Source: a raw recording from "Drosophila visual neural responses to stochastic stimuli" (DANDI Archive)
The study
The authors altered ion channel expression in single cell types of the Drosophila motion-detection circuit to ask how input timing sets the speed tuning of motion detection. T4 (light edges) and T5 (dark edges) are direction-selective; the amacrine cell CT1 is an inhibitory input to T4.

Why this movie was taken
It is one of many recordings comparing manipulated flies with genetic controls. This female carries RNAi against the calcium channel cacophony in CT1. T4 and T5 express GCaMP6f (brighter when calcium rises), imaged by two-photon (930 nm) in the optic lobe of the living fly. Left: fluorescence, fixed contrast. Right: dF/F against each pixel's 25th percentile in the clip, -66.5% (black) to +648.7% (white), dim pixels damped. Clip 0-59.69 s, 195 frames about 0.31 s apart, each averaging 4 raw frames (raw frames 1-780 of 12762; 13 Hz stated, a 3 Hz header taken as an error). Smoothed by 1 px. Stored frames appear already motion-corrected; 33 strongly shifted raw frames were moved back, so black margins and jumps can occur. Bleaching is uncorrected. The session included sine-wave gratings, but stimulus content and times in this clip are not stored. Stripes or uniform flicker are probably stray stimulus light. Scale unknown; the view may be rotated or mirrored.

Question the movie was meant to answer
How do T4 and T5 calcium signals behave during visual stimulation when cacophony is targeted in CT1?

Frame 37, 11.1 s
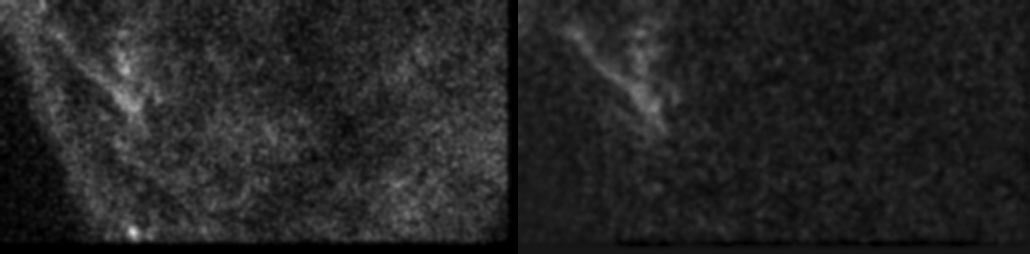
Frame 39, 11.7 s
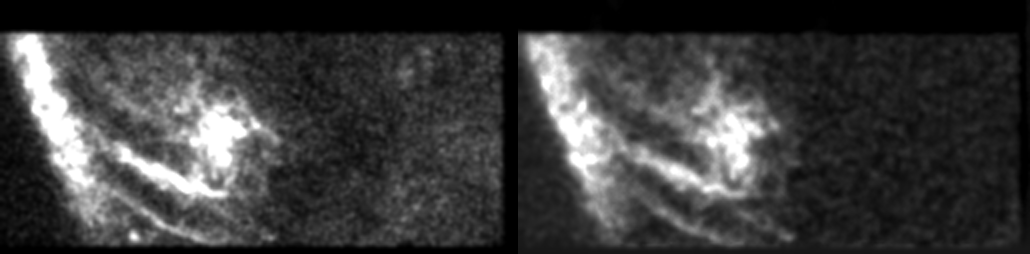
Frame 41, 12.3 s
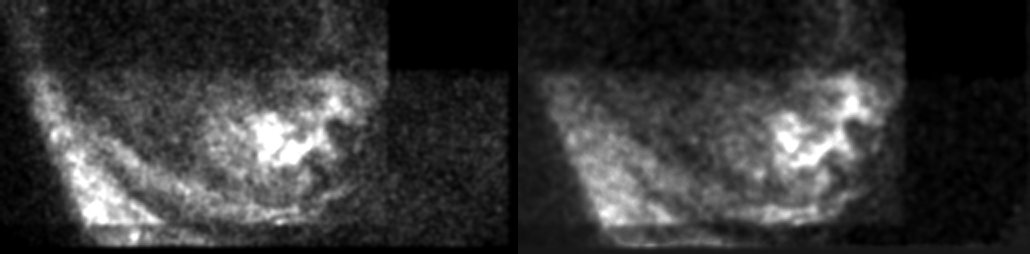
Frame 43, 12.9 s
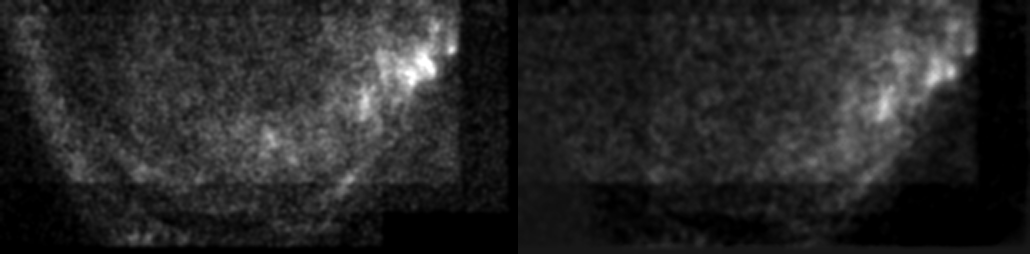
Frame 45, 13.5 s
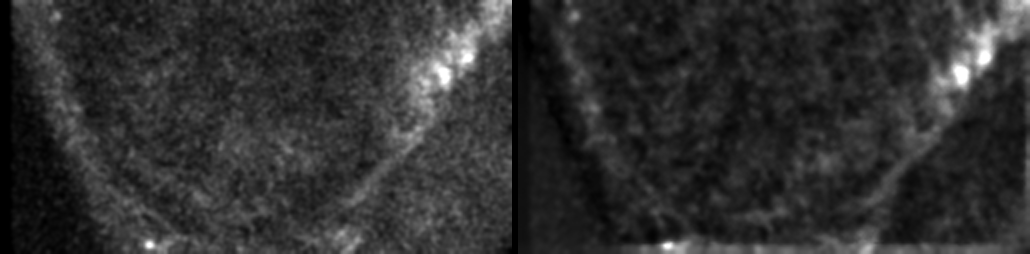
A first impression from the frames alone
Opposite bright sweeps light different arbors but the same edge band and inward strands. Seen: the outgoing wave lights a lobed inner arbor (12.3 s) and then a row of compact spots on the far rim (13.5 s). The returning wave lights a patchy cluster inside the rim (34.2 s) and a mesh (34.8 s), set farther from the edge band over most of the map. The edge band and at least one inward strand light in both sweeps. Known: T4/T5 axons are sorted by preferred direction into lobula plate layers. Inference: the shared parts hold cell bodies and fibres of mixed subtypes, and the separate parts are layers of opposite preference. This gives a within-fly readout of direction separation after CT1 knockdown. Seams and sideways offsets limit exact overlay.

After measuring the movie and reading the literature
Opposite sweeps light neighbouring layers, sharing one band
In this fly's motion-vision area, two bright sweeps running in opposite directions light partly separate neighbouring layers but the same edge band and fibres, which fits the known sorting of motion-detecting cells by preferred direction.

T4 and T5 are the fly's local motion detectors. Each has four subtypes, whose axons end in one of four lobula plate layers by preferred direction; adjacent layers prefer opposite directions. Opposite sweeps should light neighbouring layers.

First, what could not be tested. Stimulus content is not stored, and there is no layer marker, z-stack or matched CT1 control. The observation rests on one sweep each way in this movie.

Those two sweeps travel in opposite directions. After registration to resting tissue, the edge band and strands largely coincide (r 0.67 and 0.69), while the arbors do so less (0.43, against split-half values of 0.82 and 0.59). The outgoing arbors lie lower/outer in 10 of 10 position bins, by 8.9 px (6.5-11.3); comparing odd with even frames of the same sweep gives about zero. The separation is partial: many weakly active pixels are common to both, and a cruder unregistered profile overlaps.

Could processing have made this? Averaging four raw frames with different shifts makes seams in frames 41, 43 and 114, but cannot easily displace arbors while leaving strands aligned. The maximum projection mixes times, not depths, and the odd-even null passes through the same projection. Display clipping does matter: without clipped pixels the band falls to 0.43, strands to 0.60 and arbors to 0.21. The contrast remains; the band claim weakens. The 60 s excerpt gives no repeat of either sweep that could be used here. Out-of-plane movement is untested.

Of five other movies, two show the separation clearly: another CT1-RNAi fly with no moved-back frames (E1-E3 r 0.07) and a Mi1 slowpoke fly (-0.04), with depth intervals that do not overlap. Two do not (0.72 and 0.59), and one was untestable. That is 3 of 5 testable flies including this one. Like-direction pairing is clean in the Mi1 fly (0.66 and 0.55 within pairs, at most -0.04 between) but only half present in 3322 (0.53 and 0.14). Events recur at similar frames across genotypes.

The likeliest account is ordinary direction-sorted T4/T5 terminals, with band and strands carrying mixed subtypes. The layer identity is inferred; the cell-body identity of the band is untested. Nothing supports a CT1 effect, since the separation occurs in one fly without the knockdown and is missing in one with it.

The source paper could not be opened; only its abstract was read. The nearest opened account is the review PMC7069908, describing the same layer map. The finding is real, partial and already known.

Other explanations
1. Image motion or mis-registration. For: seams in frames 41, 43, 114; r can rise to 0.50-0.55 with a shift. Against: residual shifts mostly 0-3 px, band and strands align, within-sweep depth null about 0, and 3322 has no moved-back frames with residual vertical shifts of at most 2 px in E1 and E3. About 8%.
2. Out-of-plane movement exposing different depths. Untested (no z-stack). Against: strands stay in focus in both sweeps; in 2161 depth follows epoch pairs. About 6%.
3. Polarity or neuropil difference (T4 in one sweep, T5 in the other). Against: T4 and T5 of one preferred direction share a layer (literature). Polarity is not stored; not excluded for the thin outer line at right seen only in the outgoing sweep. About 6%.
4. Shared band inflated by saturation and expression. Partly true: r falls from 0.67 to 0.43 without clipped pixels; 0.37 of fine texture remains after removing resting brightness. Bears only on the band.
5. CT1 knockdown effect. No support: separation in 2 of 3 CT1-RNAi flies and 1 of 2 others; no matched control. About 2%.

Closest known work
Nearest opened: PMC7069908 (review; passages), which reports Maisak et al. 2013: two-photon imaging of T4/T5 with a different direction in each lobula plate layer, adjacent layers opposite. Same: layers by direction. Differs: gratings rather than single sweeps; the passages read do not describe cell bodies or fibres. Left as new: nothing of substance, only another example, with the shared band and strands seen alongside. Maisak 2013 itself was not found or opened.
PMC5047565 (opened): cardinal directions light specific T4/T5 sublayers, with overlap measured. Differs: GCaMP5, gratings, no CT1 manipulation.
PMC5582866 (opened): layer order (1 front-to-back, 2 back-to-front, 3 up, 4 down), shared by T4 and T5. Local stimulation.
PMC13211874 (opened): T4/T5 pixels assigned to layers A-D while C2/C3 are blocked; similar change in direction selectivity in every layer. Closest to a layer readout after loss of inhibition, but not CT1.
PMC5737883 (opened): T4c dendrite imaging; no layer overlay in the passages read.

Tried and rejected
Whole-frame overlap of the peak maps (r 0.73 over tissue): dominated by the bright shared band. Unrestricted brightest-pixel tracking of the spot: failed when the band was bright; replaced by a restricted search. Plain phase correlation: 20 px outlier in a seamed frame; not used for registration. Unregistered comparisons in other movies: repeated with registration, same conclusions. Linear travel fit for E1 and E3 in 3322 (R2 0.08, 0.02): opposite travel not claimed there. E2 and E4 are nearly silent in this movie (mean arbor peak 16 and 15, against 86 and 47), so pairing of like directions could not be tested here. Region masks were drawn by hand from the geometry.

